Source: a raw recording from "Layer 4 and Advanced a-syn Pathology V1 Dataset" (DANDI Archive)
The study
Alpha-synuclein preformed fibrils, which seed Lewy-like aggregates, were injected into mouse primary visual cortex (V1), and neuronal calcium was later imaged there in vivo. The collection follows layer 4 activity at 3-6 months (Scnn1a-Cre:GCaMP8s mice) and activity at an advanced stage at 11-13 months (Thy1-jRGECO1a mice).

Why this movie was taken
It is one of many runs and was not chosen for what it shows. Live Thy1-jRGECO1a mouse 1127, V1, 12 months after injection; the file does not say whether it received fibrils or was a control. The run is labelled DG, read as drifting gratings; stimulus times are not stored. Two-photon imaging of jRGECO1a, a red calcium indicator in excitatory neurons, brighter when they fire; it does not label aggregates. Left: fluorescence, fixed contrast. Right: rise above each pixel's 30th percentile in this clip, black 0% to white +43%; fine speckle is noise, embossed edges are tissue motion. The clip is 59.6 s from the middle of the run, 150 frames, four raw frames (10 Hz) averaged in each, about 0.4 s apart. Frames were rigidly aligned (shifts up to 6 px) and smoothed in time and space, so brief events are blurred. Spatial scale not recorded; the view may be rotated or mirrored.

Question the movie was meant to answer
Which parts of the field, if any, change in calcium signal during the run, when, and are any changes shared or separate?

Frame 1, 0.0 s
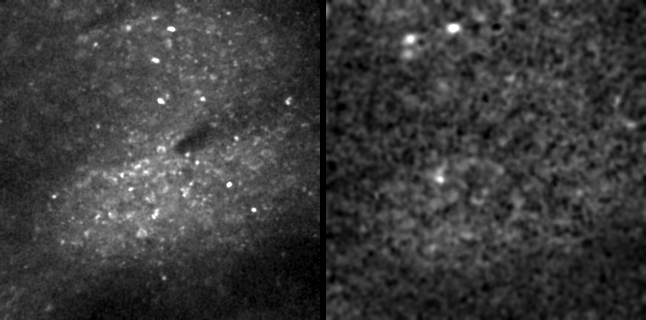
The system is a patch of mouse primary visual cortex, where excitatory neurons expressing jRGECO1a lie among a felt of dendrites and axons, the neuropil. When a neuron fires, voltage-gated channels admit calcium, which binds the sensor and brightens it; the signal then fades as calcium is pumped out, with a half-decay of only about 110-180 ms in other Thy1-jRGECO1a mice (PMC6181368). Mouse V1 neurons are known to prefer particular grating orientations, with differently tuned cells intermixed, so gratings should recruit scattered subsets, while arousal or locomotion can lift many cells together. The run tests which pattern appears a year after injection. In other work, alpha-synuclein aggregates disturb synapses and firing, but this animal's treatment is unknown and aggregates are unlabelled.

As the clip opens the network is already partly active: neuropil across the whole field sits about 11% above its baseline, so a shared rise may be under way. Two compact sites near the upper edge, a weaker neighbour beside one of them, and one site in the brighter neuropil band stand clearly above that, probably cell bodies or thick processes already firing. Most of the brightest raw puncta show little rise, so their brightness is not current activity; they may be lysosomal jRGECO1a, known from other work in V1 (PMC4846379), or age-related lipofuscin. A few ring-shaped cells suggest sensor excluded from nuclei, and the elongated dark gap is probably a blood vessel.

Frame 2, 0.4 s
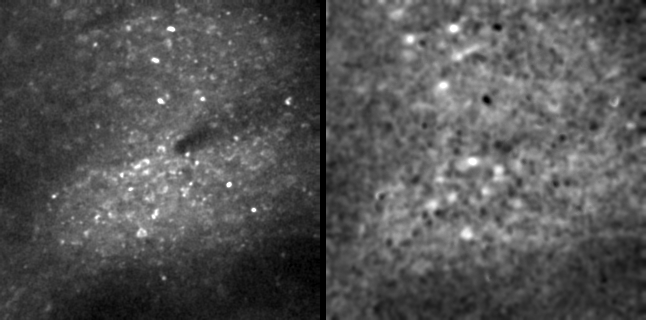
The local network moves into broad recruitment: within 0.4 s the jRGECO1a signal in the neuropil nearly doubles, from about 11% to 20% above baseline, while at least half a dozen compact sites brighten strongly above it. Most lie in the bright band, one at a cell body with a ring-like outline, and another lies above the vessel. These are probably separate neurons firing together, with the diffuse rise reporting calcium in many dendrites and axons. A grating onset or an arousal or locomotion change could do this, but neither was recorded.

Activity is not uniform. The two strong upper sites remain elevated, their weaker neighbour fades and the earlier band site has largely decayed, so cells are at different phases.

Several bright puncta now look like dark pits, yet they have brightened too, by less than their surroundings. That is expected if much of their jRGECO1a sits in lysosomes and no longer reports calcium, as in other work (PMC4846379), so the pits alone do not show that the tissue moved. The vessel profile is unchanged. The new streak near the top could be a dendrite, although a motion edge at the crescent-shaped sites is not excluded.

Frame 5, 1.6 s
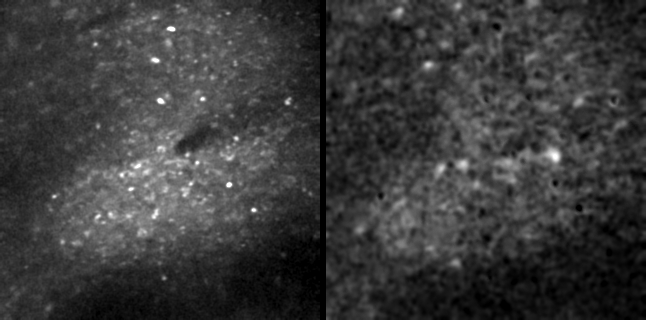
The broad rise peaks and begins to drain: neuropil signal strengthens to about 21% at 0.8 s, most clearly in the bright band, and by 1.6 s roughly half of it remains. Thy1-jRGECO1a loses half its signal in under 0.2 s in other work (PMC6181368), so a fall this slow suggests that dendrites and axons keep firing at a declining rate rather than in one volley. The vessel profile widens by about a quarter between 0.8 and 1.6 s, however, so a small focus shift probably also contributes.

Compact sites hand over rather than fading together. The ring-shaped cell low in the band weakens at 0.8 s and is lost in the background by 1.2 s, while a site beyond the vessel brightens by 1.2 s and remains the strongest at 1.6 s. Two band sites and a weaker upper one also outlast most of the diffuse signal, suggesting locally timed firing.

The upper streak is clearest at 0.8 s, then fades gradually and resembles a dendrite. My earlier reading of simultaneous firing is less secure, because focus may have exposed some sites.

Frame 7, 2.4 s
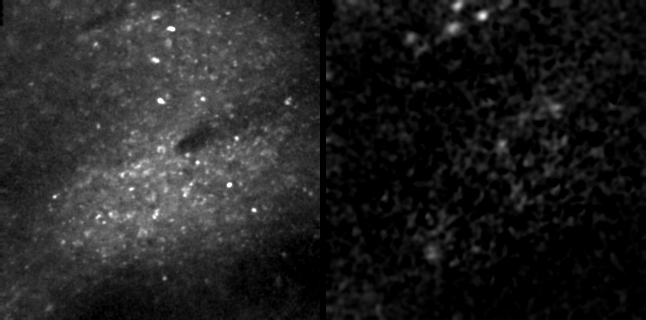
The local network returns to sparse firing: the shared neuropil rise drains away over about 0.8 s, leaving most of the field at baseline by 2.4 s. Counted from its peak the whole decline takes some 1.6 s, much longer than the sensor needs, so firing in the neuropil probably tapers off rather than stopping at once. The vessel profile narrows again over the same period, so tissue settling back into focus may add to the fall.

The strong site beyond the vessel and the two in the band lose their signal by 2.0 s, so these neurons or processes probably stopped firing.

Meanwhile, a cluster near the upper edge becomes active against the falling background: two sites lead at 2.0 s, and by 2.4 s four stand out, one matching a newly brighter spot in raw fluorescence. Their opposite course argues against a field-wide cause and suggests local, perhaps synaptically linked or similarly driven, activity. A weak site beside the vessel and a rounded, probably somatic one low in the band persist from 2.0 to 2.4 s.

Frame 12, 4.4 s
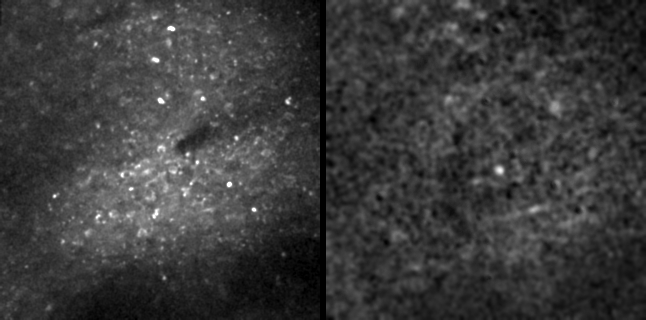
The network falls quiet and then enters a second shared rise. Neuropil calcium passes below baseline by 2.8 s and stays there through 3.6 s, consistent with a pause in firing while jRGECO1a unbinds calcium. The upper cluster does not switch off together: three of its sites dim to near baseline by 3.2 s, while one stays weakly raised to 4.0 s, so these cells or processes are not a single locked unit.

From 4.0 to 4.4 s, signal returns across the field, about 4 s after the first rise. One compact site below the vessel, faint at 4.0 s, becomes the strongest, probably a soma or thick process beginning to fire. A thin streak low in the band, also visible in raw fluorescence, suggests an active dendrite, and a site beyond the vessel, weakly raised at 2.4 s, brightens again.

A grating response or arousal could drive this recurrence. Dim and bright tissue begin to rise in step, and the gain in raw fluorescence is about three times larger in sensor-rich neuropil than in the dimmest tissue. Light from a stimulus screen should add about the same everywhere, so it can explain only a small part; calcium in dendrites and axons is the better account.

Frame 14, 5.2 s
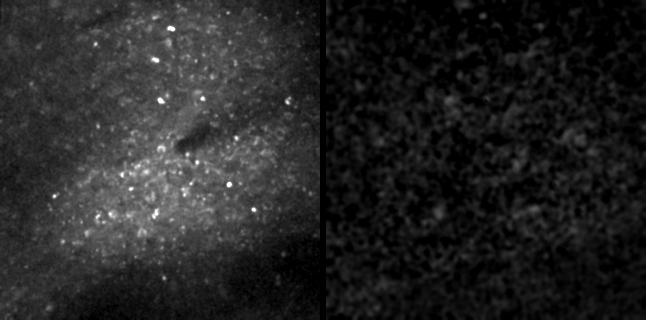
The second shared rise holds through 4.8 s, then collapses by 5.2 s. The first drained over about 1.6 s, whereas this one loses three quarters of its size within one averaged step. Such a fall is within reach of the sensor, whose half-decay is about 110-180 ms in other Thy1-jRGECO1a mice (PMC6181368), so neuropil firing that stops abruptly would explain it. The pattern of cells and the vessel profile stay the same across the drop, giving no sign that the tissue left or re-entered focus. The bright puncta lose their dark-pit look simply because the neuropil around them dims.

Individual sites follow their own timing. The strong site below the vessel and the one beyond it already dim by 4.8 s while the background holds, so these cells or processes probably stopped firing first. A neighbour beside the former brightens at 4.8 s and stays faintly raised.

At 5.2 s a rounded site low in the band, matching a newly brighter ring-like cell, emerges against the falling field, suggesting one neuron's own weak activity. The band streak leaves only a faint trace, so my dendrite reading remains tentative.

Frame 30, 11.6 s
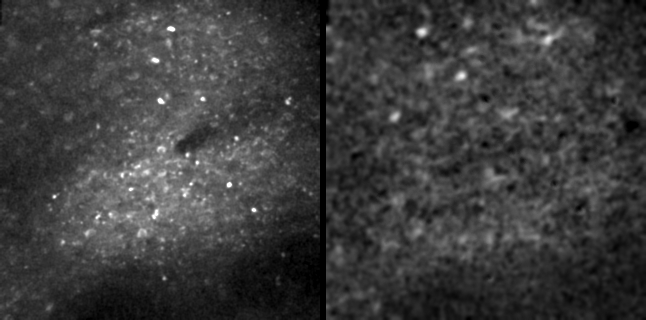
The network now shows two layers of activity: shared rises that recur, and small groups that fire on their own schedule. Field-wide jRGECO1a elevations appear at 8.4 s and 11.6 s, separated by near-baseline quiet at 9.6 and 10.4 s. With the earlier two, this gives rises roughly 3 to 4 s apart, so repeated grating presentations are plausible, though stimulus times are missing. At 11.6 s dark pits appear and the frame edge has shifted, so movement, perhaps with arousal, probably contributes.

Local firing is clearer against the quiet field. At 6.4 s several upper sites are active while the neuropil is near baseline; the strongest fades by 7.2 s and returns strongly at 11.6 s. A site below the vessel is visible at 7.2 s, before the shared rise, peaks with a neighbour at 8.4 s and leaves a trace at 9.6 s. The two shared rises recruit different compact sites, which fits mixed orientation tuning but does not demonstrate it.

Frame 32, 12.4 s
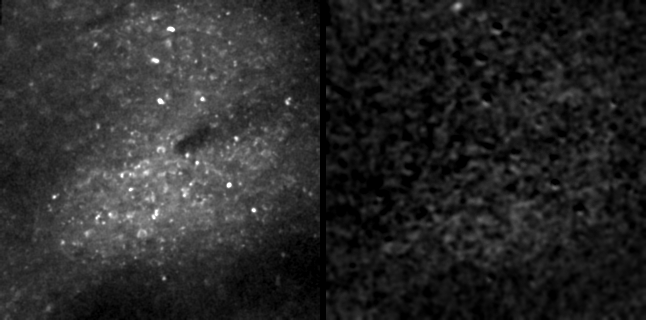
The network comes down from the fourth shared rise in two steps, though not to full quiet: the field-wide jRGECO1a signal is partly down at 12.0 s, and by 12.4 s about two fifths of it remains. That is slower than the sensor's own decay, so neuropil firing probably tapers. The remainder is slightly uneven, a little stronger in the lower neuropil band than in upper tissue, but the difference is only one or two percent and too small to show that those dendrites and axons fired longer.

The compact upper sites now decline together, faint at 12.0 s and gone by 12.4 s, unlike the staggered switch-offs earlier. A shared end to their drive is plausible. However, paired bright crescents persist at the puncta, so the tissue has not settled; cells slipping out of focus could also dim together.

One site at the upper edge goes the other way, faint at 12.0 s and clear at 12.4 s, in the same place as one of the cluster active at 2.0 s. It is probably the same cell or process firing again, though edge motion is possible.

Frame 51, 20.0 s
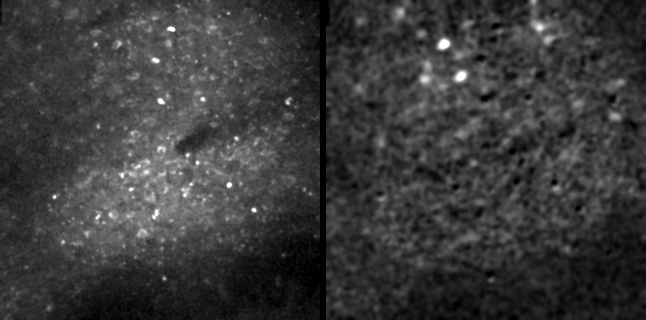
The network goes through another shared rise while an upper group of neurons fires repeatedly, with its membership changing. The field is low at 13.6 s, recovers partly at 14.8 s, and then rises everywhere to about 7% at 16.4-16.8 s, some 4 to 5 s after the previous shared peak. With that rise a site just below the vessel, seen at the 8.4 s rise, fires again and peaks at 16.8-17.2 s, together with a new site toward the far upper edge. The recurring shared rises and this returning cell fit repeated grating presentations.

In the upper group one site leads from 14.4 to 15.6 s, with weaker neighbours. The site just below it then takes over, weak at 17.6 s, strongest near 19.2 s and still strong at 20.0 s, when a third, faint at 18.8 s, joins it. Both strong sites match newly bright ring-like outlines in raw fluorescence, so they are probably cell bodies with jRGECO1a excluded from the nucleus. Shared drive with different tuning could explain this turnover.

By 20.0 s the next field-wide rise is building, with a streaky texture that points to some tissue motion on top of the activity.

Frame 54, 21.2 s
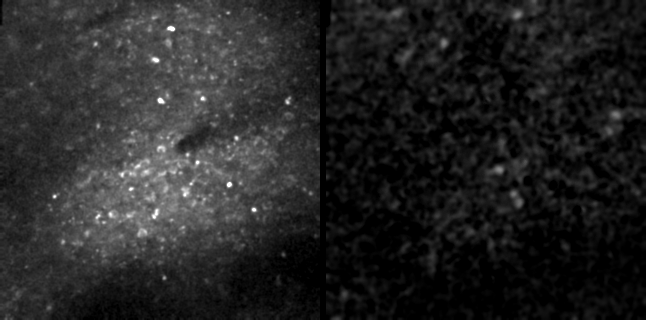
Activity passes from the upper neurons to sites in the neuropil band during a shared rise that then ends abruptly. The lower of the two strong upper cells fades first, weaker at 20.4 s and lost by 20.8 s, while its partner stays strong until 20.8 s. Two compact sites below the vessel, one just detectable at 20.0 s, stand out at 20.4 s; one then weakens while the other, in the place of the site that led at 4.4 s, peaks at 20.8 s. A pair farther down emerges at 20.8 s and remains at 21.2 s as the background falls. These opposite courses suggest separate neurons or processes with their own timing, perhaps differently tuned.

The neuropil signal is strongest at 20.4 s, about 4 s after the 16.4 s peak, eases slightly, then drops by more than two thirds within about 0.4 s. The sensor is fast enough for this if firing stops, although the tissue also settles from a slight movement at this point, which may add to the change. Stray screen light explains little: the gain in raw fluorescence was about three times larger in sensor-rich tissue than in the dimmest, whereas added light should be even.

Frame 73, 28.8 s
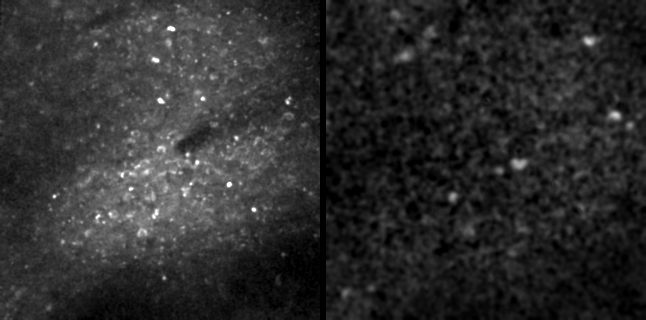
The network pauses, then the same cells are recruited again. jRGECO1a is lowest across the field at 21.6-22.0 and again near 23.2 s, with only a weak flicker between and only weak upper sites left. A shared rise peaks at 24.4 s, ebbs by 25.6-26.8 s, and returns to peak at 28.4 s, easing by 28.8 s. These peaks follow the one at 20.4 s at 4 s steps, which strengthens the case for a regular drive such as repeated gratings.

A site just below the vessel, which also fired at 8.8 and 16.8 s, is strong at 24.8 s, missing at 26.4 and 27.6 s, and strong again at 28.8 s, when the neighbour seen at 21.2 s also reappears faintly. Each time it fires close to a shared peak, as a neuron responding to a repeated stimulus would. A ring-like cell beyond the vessel is bright at 24.8, 27.6 and 28.8 s but faint at 26.4 s.

Not all activity follows the shared rise: another upper site stands out at 26.4 s over a quiet field, dims at 27.6 s and is stronger at 28.8 s. The background rises more in sensor-rich tissue than in dim tissue in raw fluorescence, so stray light can be only a small part of it.

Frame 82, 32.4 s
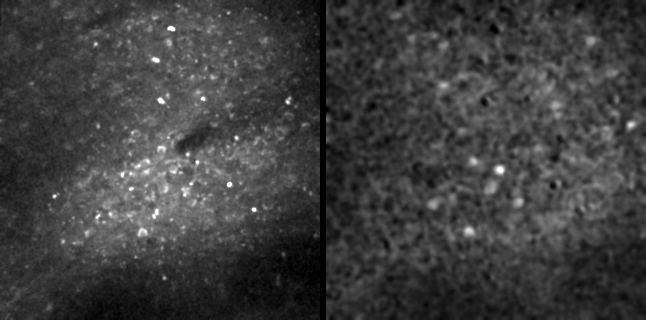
The network goes quiet, then is recruited again 4 s after the last shared rise, largely through different cells. The jRGECO1a signal collapses by 29.6 s, leaving traces at the two sites just below the vessel, flickers weakly near 30.4 s, and bottoms out at 31.2 s. A neuropil rise returns at 32.0 s and strengthens by 32.4 s, adding about three times more raw fluorescence in sensor-rich tissue than in the dimmest, which argues against stray light alone.

Neighbouring cells swap roles. Below the vessel, the site that dominated at 28.8 s stays silent while its faint neighbour, just visible at 32.0 s, becomes the strongest, as it was at 4.4 and 20.8 s. Beyond the vessel, the ring-like cell is silent and a small site beside it is active. Several band sites join, including a ring-shaped cell low in the band that also brightens in raw fluorescence. A recurring drive reaching differently tuned neurons, such as changing gratings, would explain this.

Paired dark and bright edges show that tissue moved by 32.0 s, but they change little while the compact sites brighten further, favouring real firing there.

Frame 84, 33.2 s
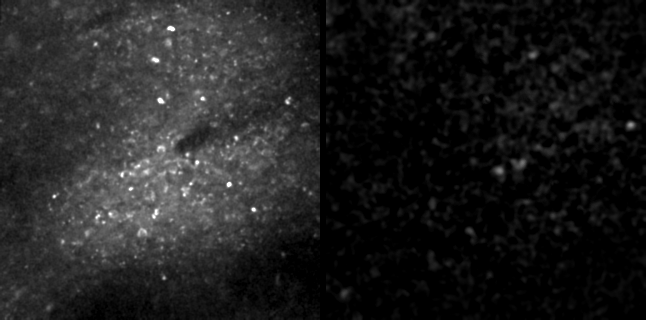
The shared recruitment ends in two stages, a modest easing by 32.8 s and then a collapse by 33.2 s, while a few neurons or processes keep their own timing. The two stages suggest neuropil firing that first weakens and then stops: with a half-decay of about 110-180 ms in other Thy1-jRGECO1a mice (PMC6181368), the sensor can follow even the second drop. The cell pattern and the vessel profile hardly change across it, so refocusing is not needed to explain it. Sideways motion is a poor explanation too, because the dark pits had largely faded by 32.8 s.

The strongest site below the vessel holds until 32.8 s and then weakens, the small site beyond the vessel also persists, and the low ring-shaped cell leaves only a trace. A notched neighbour just below the vessel, faint at 32.8 s, stands out against the falling field, suggesting later local firing, perhaps in a soma around its dark nucleus. A weak neuropil residue remains above and beyond the vessel rather than in the lower band, so no one part of the tissue is consistently the last to quieten.

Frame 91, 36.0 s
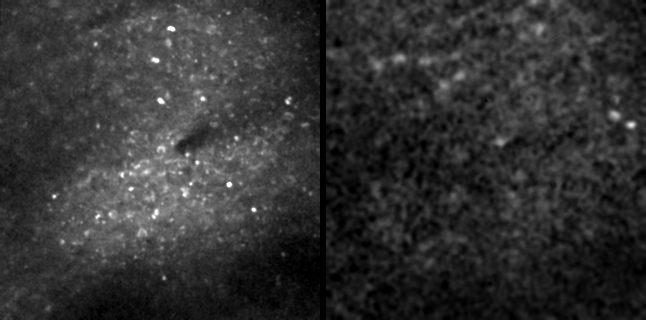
The network drops into a deep quiet, about as low as at 3.6 s, then is recruited again about 4 s after the last shared rise. By 33.6 s the local sites below the vessel are almost lost, and through 34.0 s jRGECO1a sits some 5-6% below baseline nearly everywhere. The cell pattern stays sharp and in place, so a pause in firing across the neuropil is the simplest reading.

A faint neuropil flicker near 34.8 s comes first, about midway between the shared rises as at 22.4 and 30.4 s, and compact sites then lead the recovery. By 35.2 s an upper site, two band sites and a pair beyond the vessel stand out over weak neuropil. The band sites fade from 35.6 s, while the pair persists and an upper row strengthens, joined by another neighbour at 36.0 s. Only then does the neuropil rise strongly. One of the pair appears to be the ring-like cell that was silent in the last rise, so recruitment again differs, as changing gratings could produce.

Dark pits ease as the field brightens, making sideways motion a poor explanation, though the new site at the vessel's tip, shadowed on one side, may be an edge shift.

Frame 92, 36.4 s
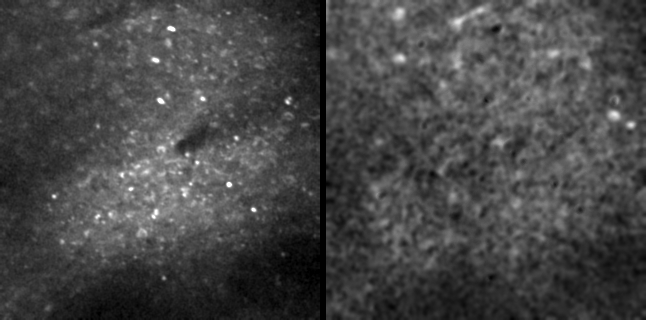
The shared recruitment strengthens while its compact members turn over. Neuropil jRGECO1a rises across the field by 36.4 s, with the largest gain in raw fluorescence where the sensor is most abundant, so dendritic and axonal calcium remains a better account than stray light alone, though a focus change could add to it.

The upper row breaks up: one site holds, several neighbours sink into the raised background, and a new compact site appears above it, with weaker ones on the vessel's far side. Beyond the vessel the pair diverges, one strengthening as the other dims, so these cells or processes are not locked together. A streak near the top, much like the one at 0.4 s, is probably a dendrite calcium has entered, but could be a motion edge. The vessel-tip site barely changes as the field rises.

The brightest puncta gain only about half as much as the tissue around them, so they look dark against it. Sensor trapped in lysosomes, or lipofuscin, would behave this way, which makes dark pits weak evidence of motion during a shared rise.

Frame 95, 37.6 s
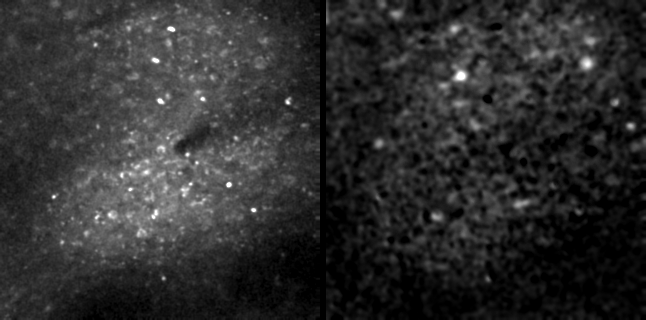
The shared rise peaks and drains, but some upper neurons fire most strongly as it ends. Neuropil jRGECO1a is at its strongest at 36.8 s, 4.4 s after the last peak, eases by 37.2 s and by 37.6 s is close to baseline below the vessel, while upper tissue still stands about 10% above it. Dendrites and axons there probably keep firing, though a small change in focal plane could also hold that tissue brighter.

At least six upper sites light up at 36.8 s. They include a new row farther along the upper tissue, whose cells were quiet at 36.0 s and only began to rise at 36.4 s, so these are different neurons from the row that broke up. Most fade by 37.6 s, while one at this row's end stays bright. An active site is replaced by one just below it at 37.6 s, in the place of the cell that led at 19.2 s; a nearby site keeps its position, so this is probably a separate cell or process rather than drift. Beyond the vessel, the stronger of the pair is lost while its partner persists.

Low in the band, a ring-like cell brightens at 37.2 s, also in raw fluorescence, but dark edges flank it. Pits deepen as the field falls, which constant puncta alone would not do, so motion or refocusing probably contributes.

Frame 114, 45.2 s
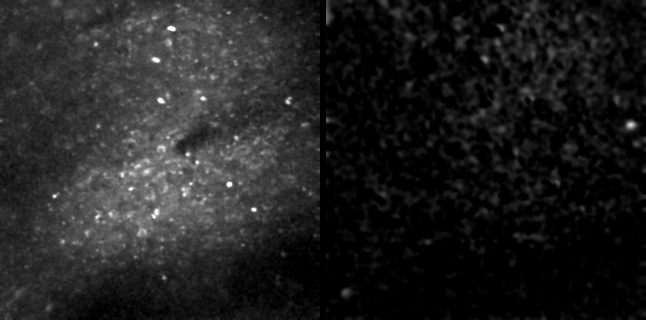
The network goes through two more shared rises, peaking at 40.4 and 44.4 s, with the neuropil band near baseline at 41.6, 42.8 and 45.2 s. Upper tissue stays several percent higher through most of this stretch, so its dendrites and axons may remain more active, or the focal plane there may have shifted slightly. The spacing supports a regular 4 s drive, plausibly gratings. At 44.0 s even the darkest tissue rises nearly as much in relative terms, but in raw fluorescence sensor-rich neuropil still gains far more, so stray screen light can be only a minor part.

The strong upper site holds through 38.8 s, is missing during the 40.0 s rise while a neighbour just above it lights up, then returns at 41.6 and 42.8 s over a quiet field. Another site, above the vessel, is clear at 38.8 s and reappears weakly at 44.0 s. Different tuning or local interactions could produce this alternation.

A small site beyond the vessel lights up with the 40.4 s rise and stays bright to 45.2 s as the field rises and empties around it, with peaks near 40.8, 42.4 and 44.8 s. These separate peaks favour repeated firing in one cell or process over slow local refocusing.

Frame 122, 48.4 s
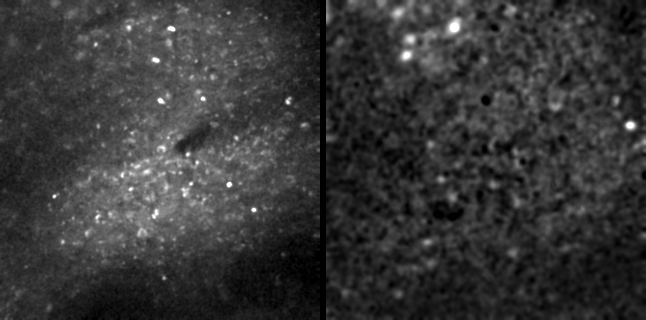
The network empties to near-silence at 45.6 s, then an upper group of neurons rebuilds activity before the main shared rise returns. One upper site is faint at 46.4 s, strong by 46.8 s and still bright at 48.4 s, matching a newly bright spot in raw fluorescence. Two close neighbours emerge by 47.2 s and strengthen to 48.4 s, when a weaker site joins near the edge. This staggered build-up suggests repeated firing in separate cells or processes, perhaps sharing input. Nearby tissue rises diffusely at 46.8 s but eases by 47.2 s while they brighten, so background does not explain them.

The site beyond the vessel weakens but never disappears, then brightens strongly at 48.0 s, favouring renewed firing over slow refocusing. A band site fires only briefly, from 47.6 to 48.0 s.

The field-wide rise at 48.4 s comes about 4 s after the last. The smaller 46.8 s rise falls roughly midway between, as weaker ones did at 22.4, 30.4 and 34.8 s, so it need not break the rhythm; a second phase of each stimulus, such as its offset, could produce it. Slight motion or focus change may contribute from 46.4 s.

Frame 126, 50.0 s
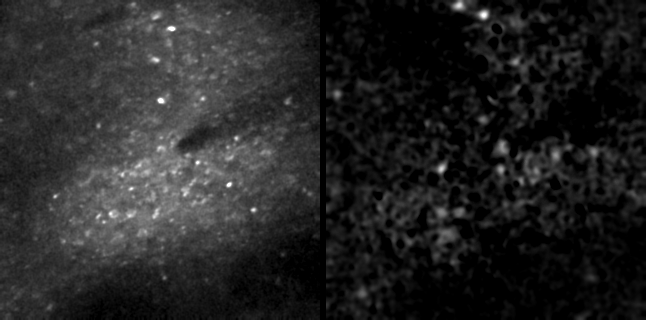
The shared activity peaks and then the tissue itself moves, so the quiet that follows cannot be read simply as neurons falling silent. Neuropil jRGECO1a strengthens to 48.8 s while the upper cells and the site beyond the vessel stay bright. By 49.2 s raw puncta smear into streaks and the upper group vanishes, although the diffuse rise partly remains. Such unlike sites disappearing together, faster than staggered firing would predict, suggests that their cells left the focal plane.

By 50.0 s the tissue is sharper but looks like a different optical section: the vessel profile is larger, several puncta are lost and others appear low in the band. Brain motion as the animal moved is the likely cause, though no behaviour was recorded. The shared signal collapses by 49.6 s, most deeply in upper tissue and beside the vessel.

Two sites at the upper edge and several in the band stand out at 50.0 s; they could be firing or newly in focus. The upper-edge two occupy the places of sites active at 2.0-2.4 s. No earlier drop in the clip changed the cell pattern this much, so the rapid falls at 5.2 and 33.2 s were not section changes of this kind.

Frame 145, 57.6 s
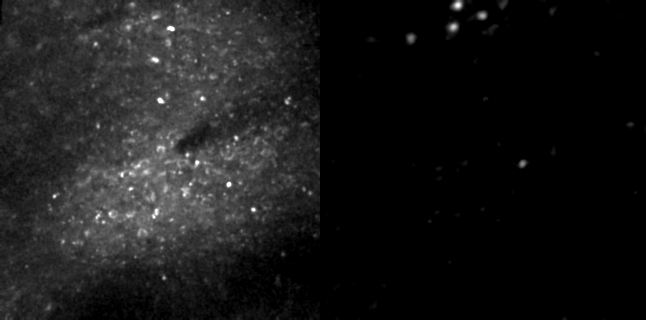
After the movement, two neighbouring sites at the upper edge stay strongly active while the rest of the network quietens, revives and quietens again. They remain bright from 50.0 to 56.4 s and are only beginning to dim at 57.6 s. jRGECO1a would clear sooner after one volley, so repeated firing is likely. Ring-like cells sharpen and the vessel profile shrinks part of the way back, which weakens my suggestion that these sites had merely come into focus, though the tissue has not fully returned.

Shared neuropil calcium drains to about 52.0 s, rises by only some 4% at 52.8 s, falls to near-silence at 53.6 s, rises again at 56.4 s and is gone by 57.6 s. Weak as it is, the 52.8 s rise comes 4 s after the 48.8 s peak and about 4 s before the next, so the rhythm continues through the movement.

Other cells keep their own timing. A ring-shaped cell low in the band, faint at 53.6 s, peaks at 55.2 s, also in raw fluorescence, before the shared rise. As the field empties at 57.6 s, a site below the pair is clear again, in the place of the one that led at 47.2-48.4 s.

